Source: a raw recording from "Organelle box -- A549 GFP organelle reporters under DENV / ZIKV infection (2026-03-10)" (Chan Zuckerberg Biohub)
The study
Live A549 human lung adenocarcinoma cells, each well carrying one GFP-tagged organelle marker, were imaged in 3D every 6 h on a spinning-disk confocal, either uninfected or after dengue or Zika virus was added. The collection allows organelle markers to be compared across these conditions.

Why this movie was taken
It is one of 16 Zika-well fields with this marker; there are also 16 dengue fields (well C5) and 29 uninfected fields (wells A5, B5). It was not chosen for what it shows and may be uneventful. Left panel: GFP-tagged G3BP1, a marker for stress granules. Right panel: label-free phase of the same field, one plane, reconstructed from brightfield. Four frames, at 0, 6, 12 and 18 h after the first frame; filming began a few hours after virus was added, and the dose is not given. Scale 0.353 µm per pixel. GFP is a maximum projection that may not span the whole cell depth, shown at gamma 0.7 with fixed contrast; the brightest parts can saturate. Bleaching, drift and focus are not corrected. No channel reports which cells are infected, and cells can move, divide or detach unseen between frames. Fields of one well may overlap and are not independent replicates.

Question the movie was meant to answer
Do the distribution and brightness of G3BP1, and the appearance of the cells, change over 18 h in a Zika-exposed well, and if so when and in which cells?

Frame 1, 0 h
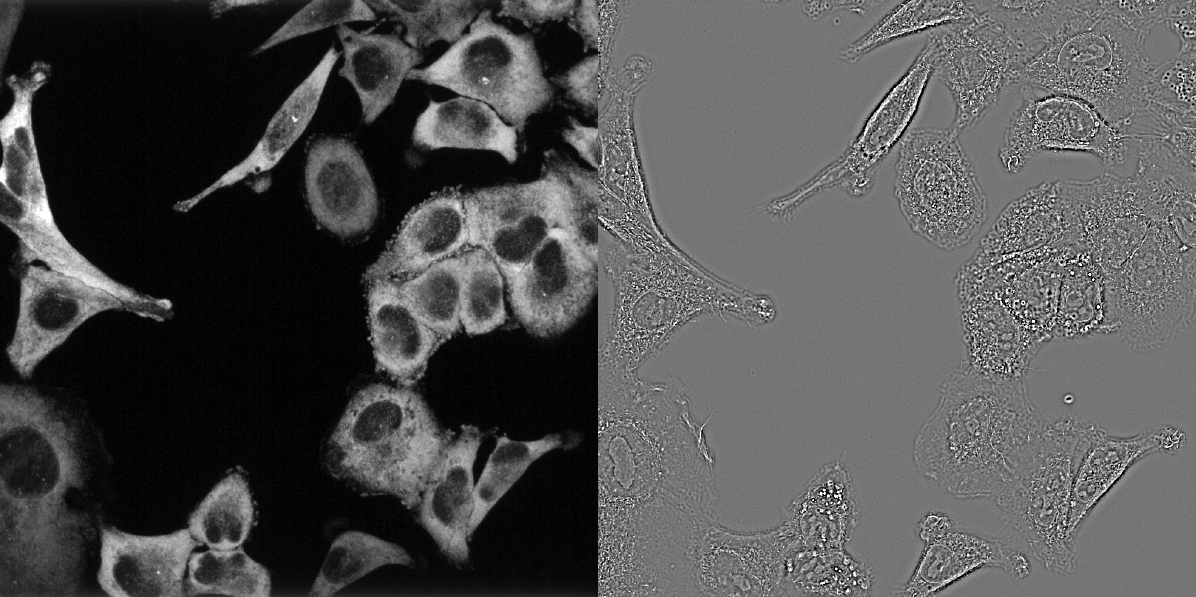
These A549 lung adenocarcinoma cells carry GFP-tagged G3BP1, an RNA-binding protein that normally stays dissolved in the cytoplasm. In other work, when stress kinases such as PKR phosphorylate eIF2α and translation initiation stalls, mRNAs released from ribosomes bind G3BP1, which condenses with them into stress granules. Zika virus makes double-stranded RNA that can trigger PKR, yet infected cells in other studies often form few granules, partly because viral proteins and RNA are reported to interfere with or co-opt G3BP1. The experiment therefore asks whether G3BP1 condenses, stays dispersed or changes in amount as exposure continues.

Now, a few hours after virus was added, nearly all cells hold G3BP1 in its dispersed state: it fills the cytoplasm and is largely excluded from the nuclei. A few cells, including a spindle-shaped one, have one or two compact bright spots over or near the nucleus, too few to suggest a full stress-granule response; they could be small condensates or reporter aggregates. Brightness differs between cells, probably through expression and thickness, with a very flat, spread cell among the dimmest. The cells are attached, some in an epithelial-like island and others elongated with protrusions, without widespread rounding. Which ones are infected is unknown.

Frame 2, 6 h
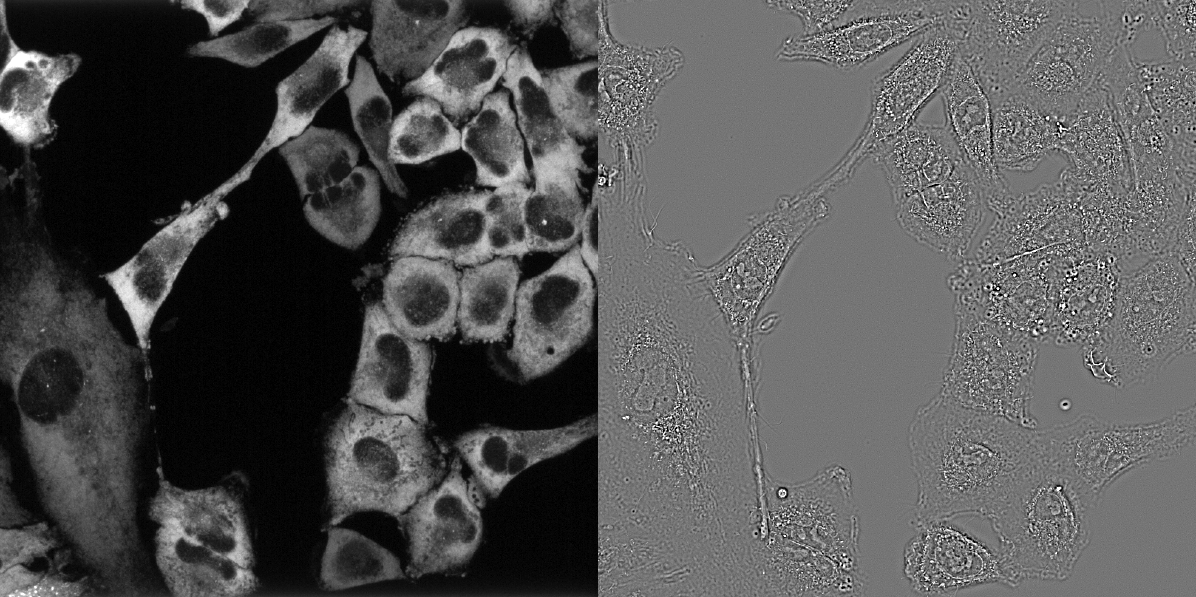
G3BP1 stays dissolved in nearly all cells 6 h on, but it has already condensed in one: a cell only partly in view at the bottom-left edge, below the large flat cell, is packed with bright cytoplasmic granules, while the cell touching it has none. The stress-granule-like response has therefore begun, in isolation. Elsewhere only single compact spots persist, including one bright spot in the island and a few tiny ones in the large flat cell, too few to indicate condensation.

The cells are motile: the left-hand group has rearranged, and a spindle-shaped cell now trails a long, thin process, probably a retraction tail. The isolated oval cell has probably divided unseen, because a boundary now separates two clusters of lobed nuclear profiles where one nucleus stood.

More nuclei now look lobed or crescent-shaped. In the bright cell at the left edge, the nucleus curves around a grainy zone with less G3BP1 than the surrounding cytoplasm. In Zika-infected astrocytoma cells, the ER gathers into a replication compartment beside the nucleus and bends it into a bean shape (PMC8699624), so this could be early infection. Recent division or ordinary A549 nuclear irregularity could look similar, and some nuclei were already indented at 0 h.

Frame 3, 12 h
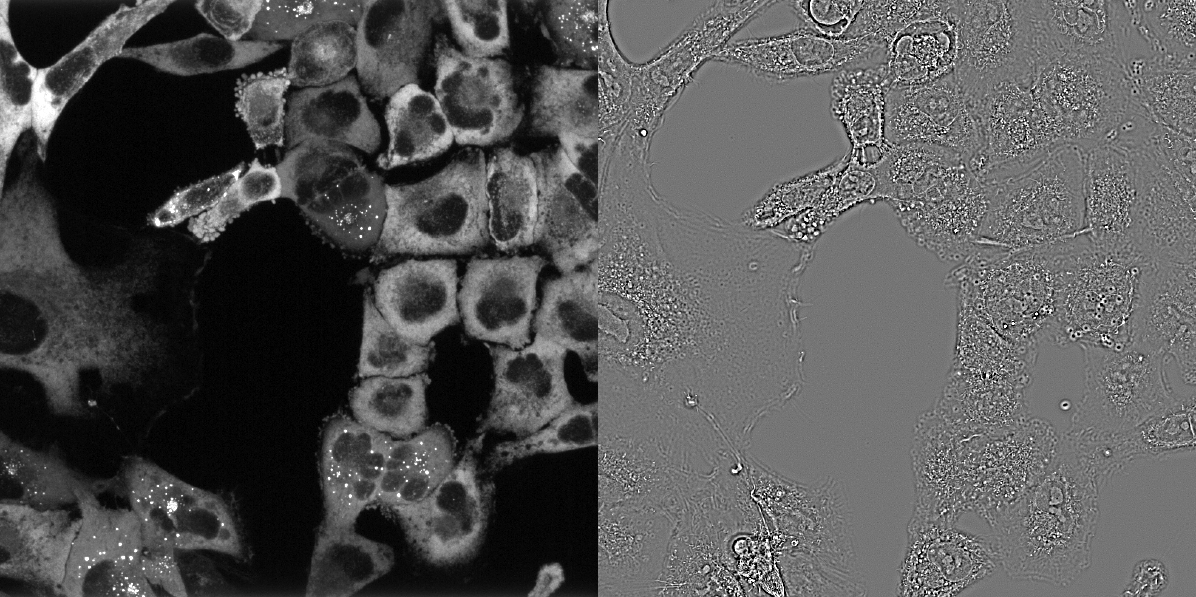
G3BP1 condensation has spread from one visible cell to about eight, each holding many bright cytoplasmic granules. It is mosaic: a cluster at the lower left, a touching pair with multilobed nuclei at the island's lower end, a cell bordering the gap and two at the top edge respond, while neighbours keep G3BP1 dispersed. The cell bordering the gap is probably one daughter of the oval cell, and its partner across the shared boundary has no such granules, so even probable sisters differ. A stress shared by the whole well should be less patchy, so cell-by-cell triggers are likelier. Viral RNA sensed by PKR is one. RNase L is another: in A549 cells given synthetic double-stranded RNA, it replaces stress granules with small, round G3BP1 bodies (PMC7008361), and these granules too are small and round, roughly 1 µm across. Infection is unmarked. Lobed nuclei do not predict the response, since several cells with them lack granules, as do the brightest cells at the upper left.

At the edge of the gap, three small, narrow cells bear blebs, and one holds dense bright clumps. They may be dying, contracting after losing adhesion, or respreading after division. Among the lower-left granule-bearing cells, phase shows a rounded, vesicle-filled mass, possibly a dying cell. The long spindle cell is no longer recognisable. The large flat cell has spread further without forming widespread granules.

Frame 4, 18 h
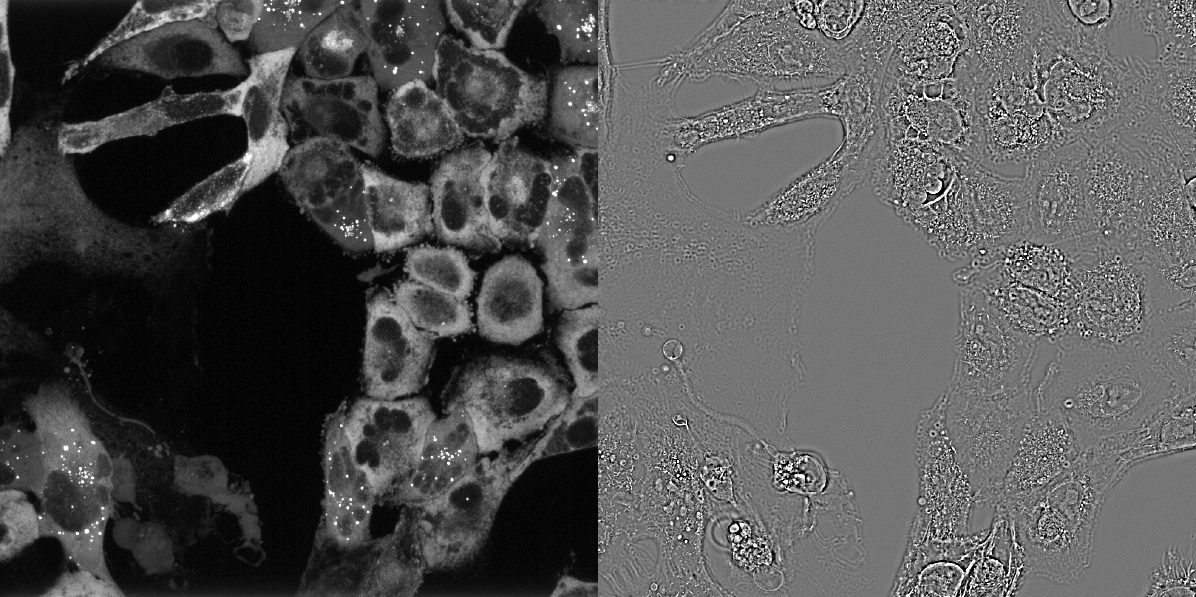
The G3BP1 granule response has persisted and reached more cells, about ten, but stays mosaic. One cell at the top edge and two on the island's right side, whose counterparts kept G3BP1 largely dispersed at 12 h, now carry many granules, while most central island cells still do not. The cell bordering the gap keeps its granules and its probable sister still has none. Two granule-bearing cells at the island's lower end are probably the earlier pair, now parted by a cell with mostly dispersed G3BP1. Granules at both 12 and 18 h suggest sustained or repeated stress, although six-hour sampling cannot exclude dissolution and re-formation. Viral RNA sensing remains plausible but unproven.

In some cells without scattered granules, G3BP1 has gathered differently, as a broad, mottled patch beside the nucleus; the clearest, in an upper island cell, was fainter at 12 h. G3BP1 has been found at Zika replication sites (PMC6613768), but cell rounding could also brighten this region.

In the lower-left cluster, one cell remains full of granules, but beside it lie faint, ragged G3BP1 remnants and rounded, vesicle-filled bodies in phase. At least one cell has probably died and leaked its cytoplasm; it may be the granule-bearing cell seen there earlier.

The blebbing cells at the gap probably survived, since smooth, elongated cells now occupy that position. One still holds dense peripheral clumps. Elsewhere in the island, two small apposed cells stand where one was, probably after division, so proliferation continues alongside stress.

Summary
G3BP1 normally stays dissolved in the cytoplasm. When translation initiation stalls, it can condense with released mRNA into stress granules. At 0 h these A549 cells kept it dispersed, apart from isolated spots. At 6 h one cell at the field's edge was already full of granules, while the rest migrated and at least one probably divided. By 12 h about eight cells, and by 18 h about ten, held bright granules, while neighbours stayed dispersed. The cell bordering the gap had granules at both 12 and 18 h, so the response may last hours in one cell, though dissolution and re-formation could go unseen.

Lobed or crescent-shaped nuclei became common from 6 h, with and without granules. At least one lower-left cell probably died by 18 h, while most blebbing cells beside the gap seem to have recovered. In A549 cells, Zika drives mainly PKR-dependent eIF2α phosphorylation that appears after 12 h and peaks at 24 h of infection (PMC10653888), which broadly suits this timing. RNase L-dependent bodies, which also contain G3BP1 (PMC7008361), would look similar here.

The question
Largely answered for G3BP1. It is dispersed at 0 h, granular in one visible cell at 6 h, in scattered cells at 12 h and in slightly more at 18 h, so onset varies between cells and begins by 6 h. The responders include lower-left cells, cells at the island's lower end, a cell bordering the gap, and cells along the top and right. Three uninfected fields (wells A5 and B5) show no granule-filled cell through 18 h, whereas two other fields of this Zika well do from 6 h, so the response goes with the virus-exposed well, but no marker shows whether the responding cells are infected. Median G3BP1 brightness within cells falls by about a quarter here and by about 5–14% in the uninfected fields; bleaching, cell spreading and thickness prevent reading this as protein loss. Cell appearance also changes, with more irregular nuclei from 6 h, transient blebbing at 12 h and probable death at 18 h. Lobed and bean-shaped nuclei, however, are common in uninfected fields too.

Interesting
1. Several upper-island cells at 18 h have nuclei curved, sometimes almost in a ring, around a broad grainy zone containing G3BP1, yet few or no granules. Near-rings of this kind also occur in another field of this well, and none was evident in the three uninfected fields. These could be infected cells with a replication compartment, in which Zika suppresses granules. Moderate confidence in the pattern, low in the cause. Stain for dsRNA, Zika NS3 and an ER marker after imaging.

2. Granule-bearing cells show weaker G3BP1 contrast between nucleus and cytoplasm. In a small hand-picked sample at 12 and 18 h, the nuclear region had about 24–52% of the cytoplasmic signal in granule-bearing cells and 10–27% in dispersed ones. Condensation may deplete dissolved G3BP1, or stress may alter its nuclear exclusion; thickness could also explain it. Moderate confidence in the pattern, low in the cause. Measure total, dissolved and nuclear G3BP1 in 3D, before and after onset.

3. Granule-bearing cells often adjoin one another, including the touching pair at 12 h, yet the two probable daughters of the oval cell differ, one with granules and one without at both 12 and 18 h. Shared lineage therefore does not fix the response; local virus spread or chance could explain the clusters. Low confidence. Track lineages every few minutes with an infection reporter, and compare PKR-knockout and RNase L-knockout cells.

